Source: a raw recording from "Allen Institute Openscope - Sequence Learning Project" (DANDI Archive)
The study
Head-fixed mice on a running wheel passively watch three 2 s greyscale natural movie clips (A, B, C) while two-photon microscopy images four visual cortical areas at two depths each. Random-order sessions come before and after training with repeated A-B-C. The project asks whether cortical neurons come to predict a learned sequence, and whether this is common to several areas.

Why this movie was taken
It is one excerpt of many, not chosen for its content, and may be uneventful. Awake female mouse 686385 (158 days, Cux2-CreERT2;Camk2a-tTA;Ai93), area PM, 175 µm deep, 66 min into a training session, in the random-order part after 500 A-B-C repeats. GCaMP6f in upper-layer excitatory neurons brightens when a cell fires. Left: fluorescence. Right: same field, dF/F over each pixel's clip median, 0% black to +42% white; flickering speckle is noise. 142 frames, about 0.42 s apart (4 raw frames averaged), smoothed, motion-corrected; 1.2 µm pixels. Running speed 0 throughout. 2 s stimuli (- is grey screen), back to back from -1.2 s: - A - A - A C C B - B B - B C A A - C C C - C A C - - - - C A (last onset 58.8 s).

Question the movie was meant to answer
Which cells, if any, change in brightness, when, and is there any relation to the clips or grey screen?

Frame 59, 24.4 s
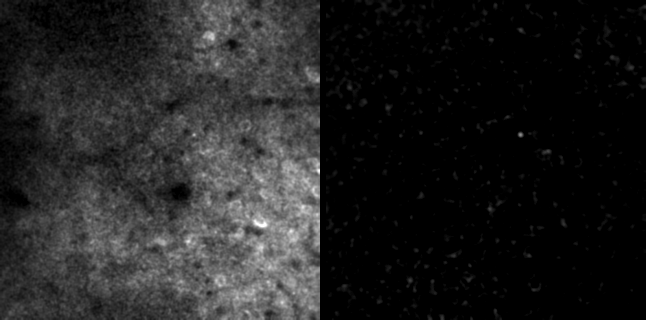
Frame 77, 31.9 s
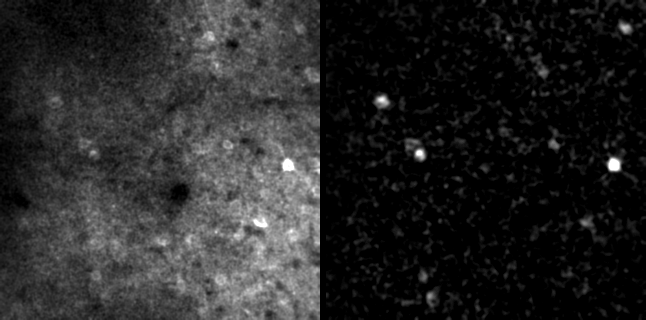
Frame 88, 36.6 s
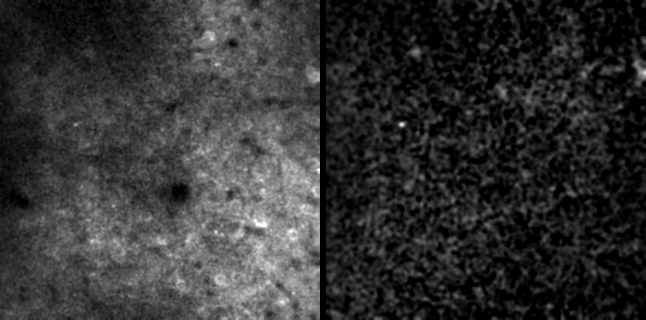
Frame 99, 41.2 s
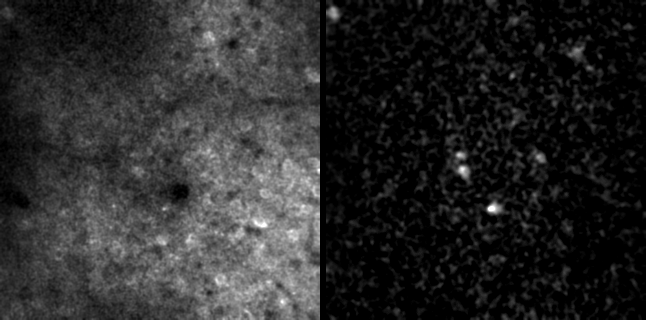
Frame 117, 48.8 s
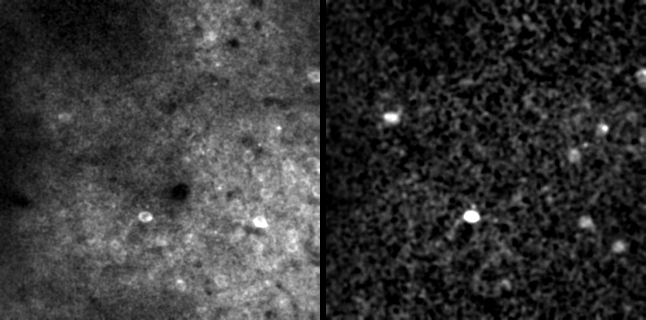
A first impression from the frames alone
A and C response strength may depend on the preceding stimulus, and the selective epoch begins at a chance B-C-A run. The notes explain the clear responses from about 27 s by brain state, but the schedule offers a rival. The random order contains B-C-A at 24.8-30.8 s, a cyclic fragment of the trained A-B-C order, and the strong C and A responses start in it. As after grey (0.8, 4.8, 8.8 s) drew none or part of the A group. As after C (28.8, 44.8 s) drew all three cells, as did A after A (30.8 s). The C site was absent or weak in both A-to-C transitions (10.8, 46.8 s) and saturated after B (26.8 s). Exceptions are clear: C after C gave none, strong and strong; C after grey gave faint, strong and none; the last A after C starts weakly and is cut off. With so few repeats, state and context cannot be separated. C-to-A counts as trained only if the repeats ran back to back, which is inferred.

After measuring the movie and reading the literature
Clip responses track network state more than context
In one minute of imaging, three visual-cortex cells answered clip A strongly on 3 of 3 showings during a 22 s spell of quiet background activity and weakly or not at all on the others, which fits a change of network state better than an effect of the clip shown just before.

The tests that would settle this could not be run: no pupil, no full random block, no pre-training block. What follows rests on one epoch in one mouse.

The first reader saw that three A-preferring somata and one C-preferring site in PM respond strongly only from about 27 s, and suggested that the preceding clip might set response strength. The response table is right. The corner cell gives 1, 3 and 29% to A after grey, then 125, 118 and 125% to A after C, A and C. Motion (0.2 px or less) and neuropil subtraction do not explain it. One detail misleads: C after C saturates the display as C after B does, and the largest C response follows grey.

State and context can be partly separated. Neuropil swings (SD 3.4%) shrink to 1.7% at about 26-48 s, then return (3.0%). Events are as frequent before as during this spell (3.30 and 3.31 per s) but stop following the swings: correlation 0.63, 0.04, 0.72, confirmed across separate halves of the field. With predecessor matched, the C site is larger inside in 5 of 5 pairs. The one A after C outside is low in 2 of 2 informative cells. Bins chosen on one trial are larger inside for 15 of 15 choosing trials, including 6 of 6 chosen outside. Two grey cells respond in the same window.

Several measurements go against a general state effect. C population patterns are no more alike inside (0.068) than outside (0.070). Over all ROIs, matched C pairs are higher inside in only 3 of 5. The number of reliable A or C cells does not beat label shuffles inside the spell (p 0.24, 0.18). Across mice, the state-amplitude relation agrees in 1 of 5 and reverses in 1. The claim is therefore limited to a few cells, mainly those for A.

The context idea keeps one support: three trained transitions have larger summed responses, even with state in the model. Counting event onsets, which removes calcium carry-over, the difference inside the spell is not significant (p 0.18). Other movies give mixed signs, and a test that does detect context in grey trials finds none for clips. Whether the B-C-A run started the spell cannot be timed, since the start is uncertain to 20-28 s.

Most likely, waking desynchronisation let a few cells follow the clip, a known kind of effect (PMC7758730). That it is arousal, and causal, is inferred.

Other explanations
(a) Preceding clip or trained-transition gain as main cause (about 8%). For: summed responses at the 3 trained transitions are larger (+1.53 SD, p 0.01), also with state in the model (1.20 ± 0.53) and inside the epoch (3 vs 6 clips, one-sided p 0.035). Against: counting event onsets, which removes calcium carry-over, 3 vs 6 gives p 0.18 (6, 8, 13 vs 9, 2, 3, 11, 6, 6); all 3 lie inside the epoch and 2 of 3 are clip A; the 58.8 s trial and matched C pairs disagree; 0 of 5 other movies.
(b) The chance B-C-A run started the epoch (about 3%). Timing is uncertain to 20-28 s, so coincidence cannot be excluded. Neuropil leaves its last trough at 25.2 s, in a B after grey, before the first trained transition at 26.8 s. Four cyclic runs in 886 are not followed by clearly quieter neuropil (1.44 to 1.54, 1.55 to 1.35, 1.24 to 1.33, 1.30 to 1.28).
(c) Focus shift, motion or processing (about 2%): shift at most 0.2 px, image correlation 0.90/0.89/0.90.
(d) Chance sparse firing in hand-picked cells (about 15%): label shuffles inside the epoch do not exclude it for A or C; cross-validated selection and the coupling change argue against it.

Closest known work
Nearest: PMC7758730 (opened, passages). Widefield GCaMP in mouse cortex; low-frequency fluctuations fall in engaged periods and responses are more likely then; cites more reliable sensory representations in desynchronised states. Same: calcium readout of state and better responses. Left as new here: only one instance, in single PM cells of a still mouse passively watching clips.
PMC5670198 (opened, passages): monkey V4, waking desynchronised trials code natural images better. Differs: species, spikes, task.
PMC8397750 (opened, passages): mouse V1 movie responses are sparse episodes fixed in time but variable in gain over weeks. Differs: timescale, no state switch.
PMC9020820 (opened, passages): mouse dLGN movie responses; locomotion raises rate but lowers reliability. Differs: here the mouse is still.
PMC10849505 (opened, passages): V1 layer 2/3 sequence learning; no significant substitution error, but a decoder separates sequence contexts. Closest to the reader's idea; gratings, multi-day training.
PMC12803279 (opened, passages): global context shapes V1 responses in an oddball design.
PMC10089924 (not opened, abstract only): noradrenaline, astrocytes and synchrony in mouse visual cortex.

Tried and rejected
Same-predecessor trials more alike: main p 0.27, others 0.26-0.65; the same test found context in grey trials of 006 (p 0.001), so it can detect one. General state-reliability relation across movies: no consistent result. Trained-transition amplitude: large but lost when event onsets are counted. A level-based change-point fit was drawn to slow drift and replaced by difference and high-pass fits.
Could processing have produced it? One fixed baseline and contrast serve the whole clip, so they cannot create an epoch; neuropil subtraction does not matter. Averaging 4 raw frames blurs onsets to 0.42 s. The one-minute excerpt is the main weakness: it holds one epoch, all A-after-grey trials fall before it, and the last A is cut at 0.5 s.

